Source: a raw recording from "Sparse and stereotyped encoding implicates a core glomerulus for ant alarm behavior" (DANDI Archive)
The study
The authors image odour-evoked calcium in the antennal lobe, the brain's first smell centre, of living clonal raider ants (Ooceraea biroi). They ask how alarm pheromones are represented across its glomeruli and how alike this is between individuals. The collection covers alarm pheromones, general odorants and a paraffin oil control.

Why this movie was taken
It is one trial of the unilateral alarm pheromone set, with 3% 4-methyl-3-hexanol given from 2.3 to 7.3 s. The animal is a worker 91-98 days into adulthood (ObirOrco-QF2, 15xQUAS-GCaMP6s, ie1-DsRed). GCaMP6s is in olfactory sensory neuron axons and brightens as calcium rises. Right antennal lobe, nominally lateral up and anterior right, though the picture may be rotated or mirrored. Left panel: fluorescence, dim planes brightened. Right panel: largest dF/F among planes against the first two volumes, black 0% or less, white +247%; falls are not shown. 40 volumes, about 1.2 s apart, 0-47.18 s; 0.385 µm per pixel. Maximum projection of 8 of 33 planes (35-140 µm deep), so depths are merged. Sideways shifts were corrected per plane, not depth drift or bleaching; movement can cause speckle, patches or bright edges at right. The trial was not chosen for its content and may be uneventful.

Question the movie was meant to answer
Does fluorescence in the lobe change around this odour pulse and, if so, where, when and for how long, and can it be told apart from tissue movement?

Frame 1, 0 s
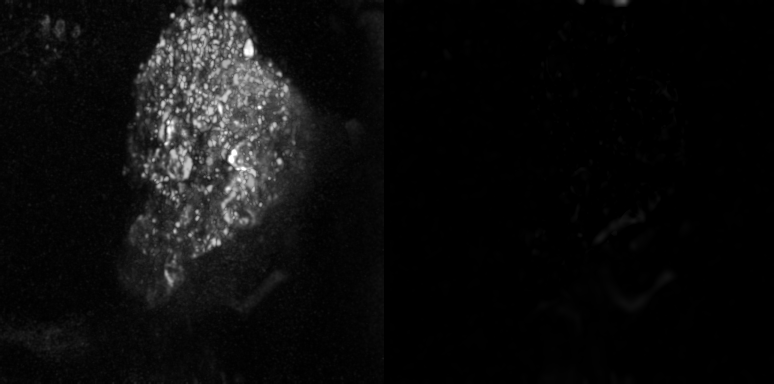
The antennal lobe is at rest, about two seconds before the odour arrives, and its sensory axons show only baseline calcium. Olfactory sensory neurons in the antenna send axons here. In insects generally, neurons sharing a receptor converge on the same glomeruli, where they contact projection neurons and local interneurons. When odorant opens receptor-Orco channels, the neurons spike and calcium enters their terminals, driving transmitter release. GCaMP6s sits only in these incoming axons, so it reports the lobe's input, not its output cells.

The labelled axons fill the lobe with a dense mosaic of bright puncta and small rounded patches, probably terminal swellings and pieces of glomeruli, though merged depths prevent outlining single glomeruli. Their brightness reflects reporter amount and resting calcium together, so the brightest spots need not be the most active.

The dF/F panel is nearly empty, as expected for a volume that helps define its own baseline. Faint streaks follow the lobe's lower margin and an elongated structure outside it, more likely slight tissue movement than axon activity.

The experiment asks whether 4-methyl-3-hexanol, an alarm pheromone, recruits a few glomeruli or many. A true response should fill glomerulus-sized patches in time with the pulse; movement should trace edges.

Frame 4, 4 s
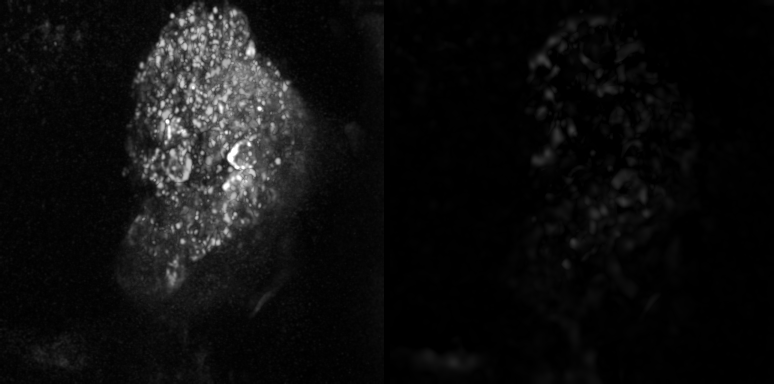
The sensory axons show no clear glomerular response as the odour pulse begins; the tissue itself is moving. The elongated structure outside the lobe already changes shape between 0 and 1.2 s, before odour, so neither an air pulse nor a startled contraction is needed to explain the movement. At 2.4 s, right around odour onset, dF/F rises as a thin rim along the lobe's upper margin, as scattered speckle within it, and in faint tissue outside it. This looks abrupt partly because it is the first volume that did not help set the baseline. By 3.6 s the rim has weakened but the speckle remains. Calcium entry into axons sharing a receptor should fill a whole glomerulus, so rims and signal outside the lobe fit movement better.

The bright crescent of axons, probably a glomerulus edge, lengthens, and a spot beside it brightens, both already by 1.2 s, while a bright terminal at the lobe edge dims, so depth drift probably carries different axon segments into the imaged planes. A faint rounded patch near the crescent is the best candidate for real activity, but its dF/F is no stronger than the surrounding speckle. A weak response could be hidden here.

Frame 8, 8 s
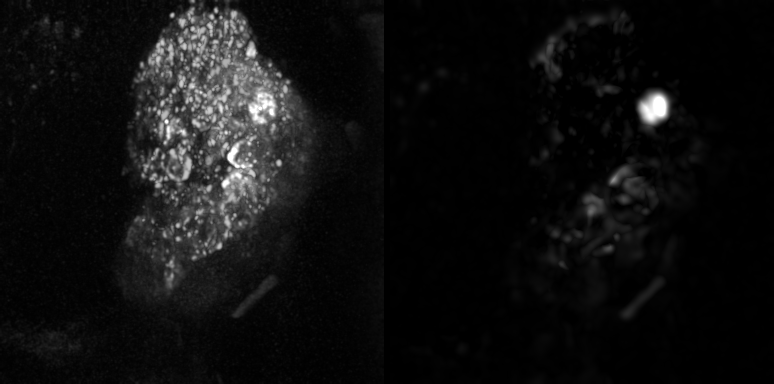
Sensory axons in one compact territory near the lobe's edge are now taking up calcium strongly, probably because 4-methyl-3-hexanol has activated the receptor neurons converging there. The patch is barely detectable at 6.1 s, clear at 7.3 s and near the top of the dF/F range by 8.5 s, when its terminals also stand out in raw fluorescence. It fills a glomerulus-sized area about 10 µm across while neighbouring terminals hold their places, so movement is a poor explanation. The half nearer the lobe's edge leads, with about 2.5 times the other's dF/F at 7.3 s, before both approach the ceiling; these may be adjacent glomeruli or one unevenly active glomerulus.

The rise starts almost four seconds after nominal onset and continues past nominal offset. GCaMP6s alone is too fast for that lag (it rises in about 0.2 s in mouse sensory neurons, PMC5898788), so slow odour arrival and clearance probably contribute.

The patch beside the crescent is now a less convincing candidate: its arcs wax and wane between volumes, as drifting edges would. A rounded spot nearby flares at 4.8 s, falls back and rises again, and remains unresolved. Most of the lobe shows no comparable rise, so strong input is sparse so far, as reported for alarm pheromones in this species (PMC11265976).

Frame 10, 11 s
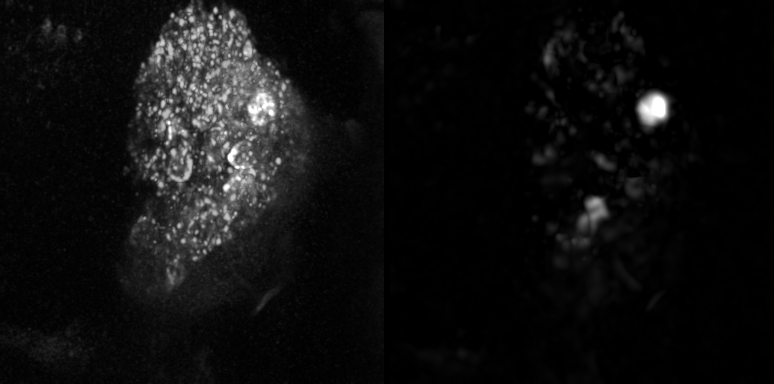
The responsive receptor-neuron axons are holding high calcium well after the odour should have ended at 7.3 s. Their territory stays in place and near the display ceiling through 10.9 s, about 3.6 s past nominal offset. One half looks fullest at 9.7 s and slightly dimmer by 10.9 s, while the other stays near maximum, so the halves may differ in time course; clipping could hide changes in the brighter one. Lingering odorant or continued firing probably sustains the calcium, with slow GCaMP6s decay adding to the tail.

Meanwhile the tissue moves: the elongated structure outside the lobe appears doubled at 9.7 s, then shorter and displaced. The arcs beside the crescent fade across this shift, strengthening the movement explanation for them. The rounded spot nearby instead brightens and spreads into a two-part patch, still much weaker than the main response. It could be a late, weaker glomerular input, but its changing outline during movement leaves this unsettled.

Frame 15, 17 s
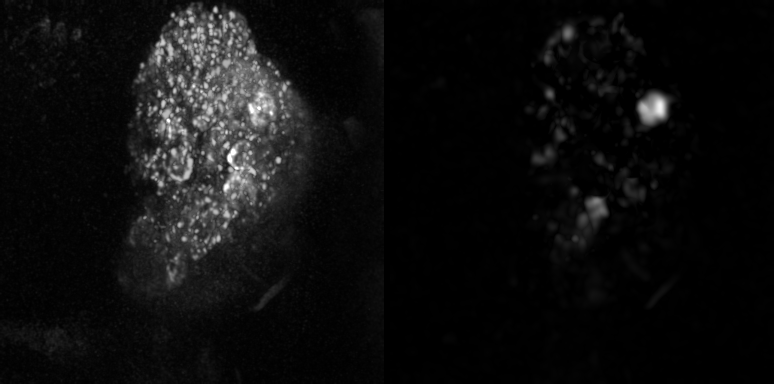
The responsive sensory axons are now slowly losing calcium, so their glomerular input is decaying rather than switching off. Their territory stays in place, but its saturated core has already shrunk to less than half its greatest extent by 12 s, and by 16.9 s nothing in it is clipped and the raw fluorescence has faded too. Neighbouring terminals stay bright, so general bleaching cannot explain so local a fall. Signal remains strong almost ten seconds after nominal offset, longer than GCaMP6s decay alone would probably give; lingering odorant, continued firing or slow calcium clearance could contribute. Both halves are falling, and the brighter one now exceeds the other by only about a third, much less than during the rise. That suggests different time courses, though clipping hid the brighter half's peak.

The weaker two-part patch persists at its site and dims gradually by 16.9 s, while the arcs beside the crescent stay weak. That favours a second, weaker glomerular input over passing flicker, but a lasting depth shift could look similar. Arcs along the lobe's upper margin strengthen and then break up, fitting continued tissue movement, and a terminal there has begun to brighten steadily.

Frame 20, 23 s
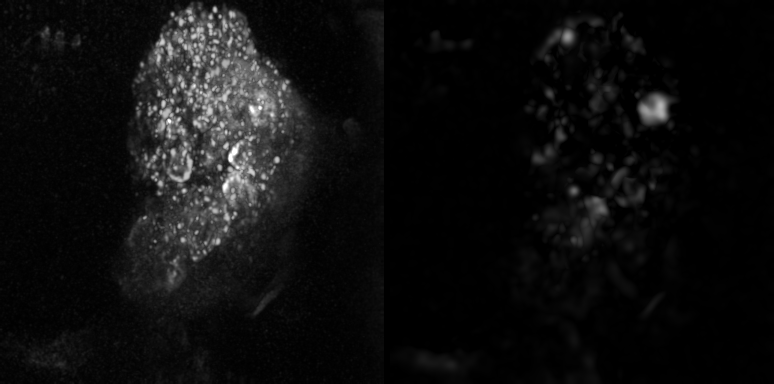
The responsive sensory axons keep losing calcium slowly, yet almost 16 s after nominal offset their territory is still the strongest signal in the lobe. It dims gradually through 23 s without changing place or outline. The brighter half falls more, so the halves become more alike and a darker notch shows between them. They may be recovering at different rates, or merged depths may mix unequal terminals. GCaMP6s decays within seconds in other neurons, so this tail probably means calcium itself remains raised, through lingering odorant, continued firing or slow clearance.

Movement recurs around 19-21 s: a rim flares along the lobe's upper margin, tissue outside brightens, and the elongated structure shifts. The main territory barely responds, further separating it from motion. The arcs beside the crescent return by 22 s without a new pulse, again fitting drift. The weaker two-part patch dims and blurs into its surroundings, compatible with a fading second input but still not separable from depth change.

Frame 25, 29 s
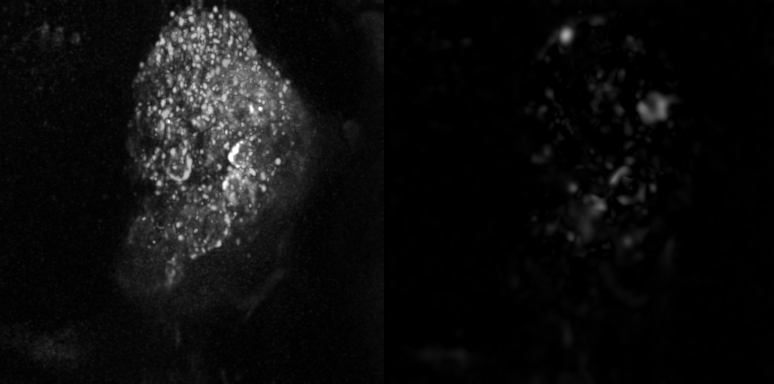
The responsive sensory axons are still slowly clearing calcium, and almost 22 s after nominal offset their input territory has not returned to baseline. Both halves fade further by 29 s within an unchanged outline, and the notch between them deepens, so the area looks more like a horseshoe. The two halves are now almost equally bright, so the one that led the rise has also recovered faster. The notch could separate two glomeruli or mark faster-recovering terminals within one; merged depths cannot decide. Lingering odorant or slow calcium clearance remains the likely reason for so long a tail.

Tissue movement explains much of the rest. The arc beside the crescent is stronger at 25 s and 28-29 s, when the elongated structure outside the lobe is displaced or blurred, and weaker at 24 and 27 s, when that structure is sharp. The weaker two-part patch does not follow that flicker: it has faded smoothly to under half its 11 s level, roughly alongside the main territory, although its outline is breaking up, so a second input remains possible. A terminal-sized spot at the upper margin now outshines the main territory, but it has brightened steadily while that territory faded and adjoins a flickering rim, so lasting depth drift is more likely than odour-driven calcium.

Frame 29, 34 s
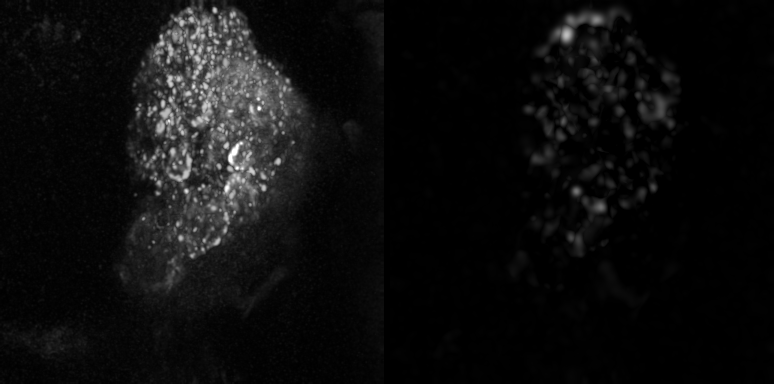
The responsive sensory axons have lost most of their extra calcium, and by 34 s, almost 27 s after nominal offset, their input territory barely exceeds the surrounding speckle. The horseshoe stays in place and fades in small steps, halving about every 9 s since 17 s, so this remains a slow return toward baseline rather than an abrupt shutdown. A faint residue persists, but at this level tissue movement could contribute to it.

The rest of the lobe changes differently. Between 29 and 30 s, terminal-sized speckle appears across most of it, the rim along the upper margin flares and the arc beside the crescent vanishes. Such simultaneous gains and losses fit a depth shift that places different axon segments in the imaged planes; weak, widespread spontaneous firing is possible but would not explain the rim. The speckle then persists, suggesting the tissue settled in a new position. The weaker patch drops with this shift and becomes more compact again by 33-34 s without a new pulse, so its brightness now reflects movement as much as calcium and cannot settle whether it was a second odour input.

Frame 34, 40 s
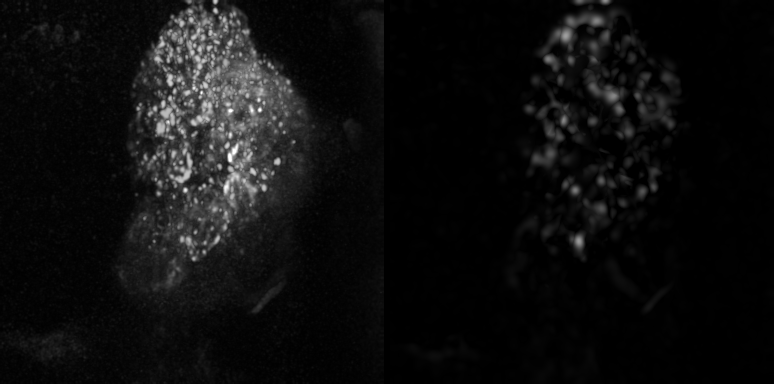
The responsive axons have now returned nearly to baseline: by 40 s, almost 33 s after nominal offset, their input territory is only a faint, broken ring, dimmer than several terminals elsewhere. It briefly fills in at 35 s, then fades again. Because the elongated structure outside the lobe changes shape between the same volumes, that rebound is more likely movement than renewed receptor firing, so the last residue is not a reliable measure of calcium.

The larger change is a second depth shift. Around 38 s, small terminal-sized patches brighten across much of the lobe, including a cluster inside it and a spot at its lower tip, and they persist to 40 s. The bright crescent shortens and breaks up in the raw fluorescence meanwhile, as expected if different axon segments entered the imaged planes. No odour pulse explains a late, scattered rise, and it fills no single glomerulus-sized area; spontaneous activity could add to it. The upper-margin spot dims somewhat, keeping it separate from the odour response.

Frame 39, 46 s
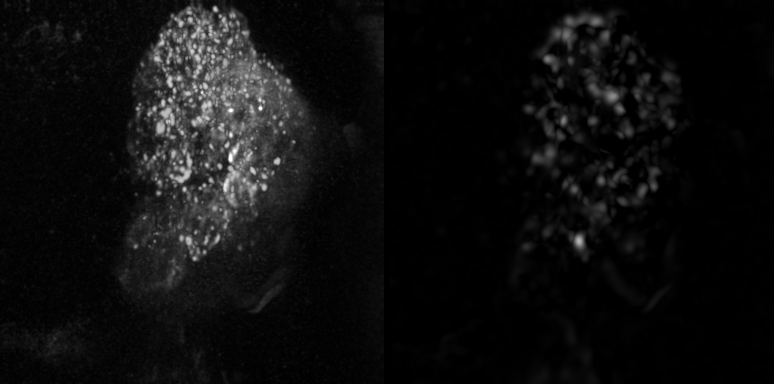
The responsive axons' input territory can no longer be told from its surroundings: the faint ring left at 40 s breaks up and merges into the speckle by 46 s, almost 39 s after nominal offset. Their calcium is probably at or near baseline, but movement now sets the limit of what can be detected.

The remaining signals behave like shifting tissue. Arcs beside the crescent flare at 41-42 s, largely disappear by 44-45 s and partly return at 46 s, without a pulse. At 45 s the elongated structure outside the lobe nearly vanishes while the lower-tip spot and the central cluster dim; all three recover at 46 s. Axons and outside tissue changing together points to depth movement more than spontaneous firing.

Overall, this trial supports one strong, local, slowly decaying input, in one or two adjacent glomeruli, that is distinct from motion. A second input remains unproven, and weak responses elsewhere could be hidden.

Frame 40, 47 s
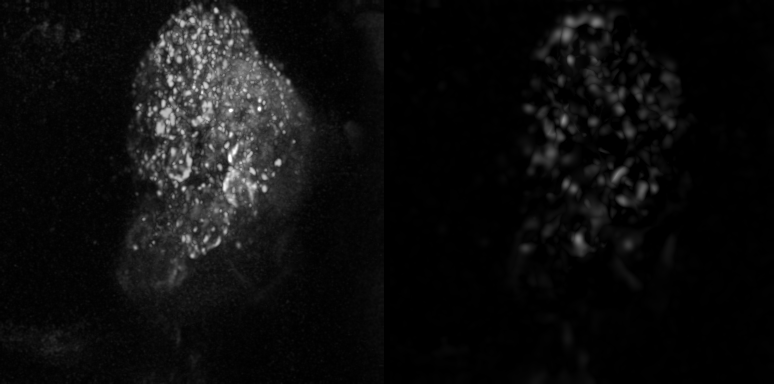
The sensory axons end the trial with no renewed odour-like input: almost 40 s after nominal offset, no glomerulus-sized territory rises above the speckle, so the strong response has not visibly restarted. Its calcium is probably near baseline, though a small residue could be hidden.

The last change is another tissue shift. Between 46 and 47 s the central cluster and lower-tip spot dim while the arcs beside the crescent strengthen into short, curved segments, and the elongated structure outside the lobe nearly disappears from the raw fluorescence. Axon segments gaining and losing signal as non-lobe tissue moves fits depth drift better than firing. The coupling is not fixed, however: at 45 s that structure also faded, but the arcs were weak, so the tissue probably moves in more than one direction, and some spontaneous activity cannot be excluded.

The trial therefore still supports one local, long-lasting input separable from movement. Another trial of the same odour in this ant shows a matching rise at the corresponding site, appearing at 7.3 s, so the input is reproducible; a paraffin oil control is still needed to tie it to the odour.

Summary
Olfactory sensory neurons carry odour information from the antenna into the antennal lobe, where, in insects generally, axons sharing a receptor converge on the same glomeruli. GCaMP6s reports calcium in these axons, so the movie shows the lobe's input, not its output. At 0 s the axons were at baseline, and none responded clearly in the first seconds of the pulse. Axons in one compact territory, about 10 µm across near the lobe's edge, then took up calcium: faintly at 6.1 s, clearly at 7.3 s, and near the display ceiling from 8.5 to 10.9 s, after nominal odour offset. Calcium was already declining by 12 s and later halved about every 9 s, yet this territory was still the strongest signal at 23 s. It barely exceeded the surrounding speckle by 34 s, was a broken ring at 40 s and could not be distinguished by 46 s. Meanwhile the tissue moved repeatedly, beginning before the odour and most clearly around 30 and 38 s, probably bringing different axon segments into the imaged planes and producing scattered gains and losses.

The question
Largely answered. Fluorescence rises strongly in one glomerulus-sized territory, possibly two adjacent glomeruli, from about 6 s, peaks near 10 s and lasts until roughly 34 s. The area fills, its terminals brighten in the raw image, and it stays in place through 23 s. Movement instead gives rims, arcs and scattered speckle, as at 40 and 47 s, so the main response can be told apart from it. The exact end cannot. A second trial of this odour in the same ant repeats the response at the corresponding site, and two other ants show a strong patch at a similar place with the same onset, whereas 4-methyl-3-heptanone in this ant leaves that site almost silent. A weaker two-part patch that peaks at 11 s and fades smoothly to 29 s is probably a second input: both other ants have an odour-timed patch in a similar relative position. It is not certain, because the site flickered at 4.8 s here and was already raised by 2.4 s in the repeat trial. No oil control was seen.

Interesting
1. The input starts nearly four seconds after nominal onset and greatly outlasts the pulse. All four trials of this odour that were compared, from three ants, become clear only at about 7 s, so a shared cause such as slow odour delivery probably explains the lag; a related protocol also measured its peak several seconds after valve switching (PMC11265976). The long tail could be lingering odorant, prolonged firing or slow calcium removal. Measuring odour at the antenna with a photoionisation detector, alongside antennal recordings and shorter pulses, would separate these.

2. The territory's two halves keep different time. The half nearer the lobe's edge leads about 2.5-fold at 7.3 s, still leads by a third at 17 s, and has lost its lead by about 31 s, leaving a notched horseshoe. They could be neighbouring glomeruli or unevenly active parts of one. The difference is clear except where clipping hides it; its meaning is uncertain. Unmerged planes, an anatomical stain and a range of concentrations could show whether the halves have separate boundaries or sensitivities.

3. The responsive territory is unremarkable at 0 s, about as bright as the average for the lobe, and its raw fluorescence then more than doubles, while many brighter terminals show no comparable rise. An unusually dim baseline is therefore unlikely to explain the strong dF/F by itself, and resting brightness does not predict which axons respond, although dim planes were brightened for display. Staining for GCaMP after imaging, or saturating it with calcium, would separate reporter amount from resting activity.

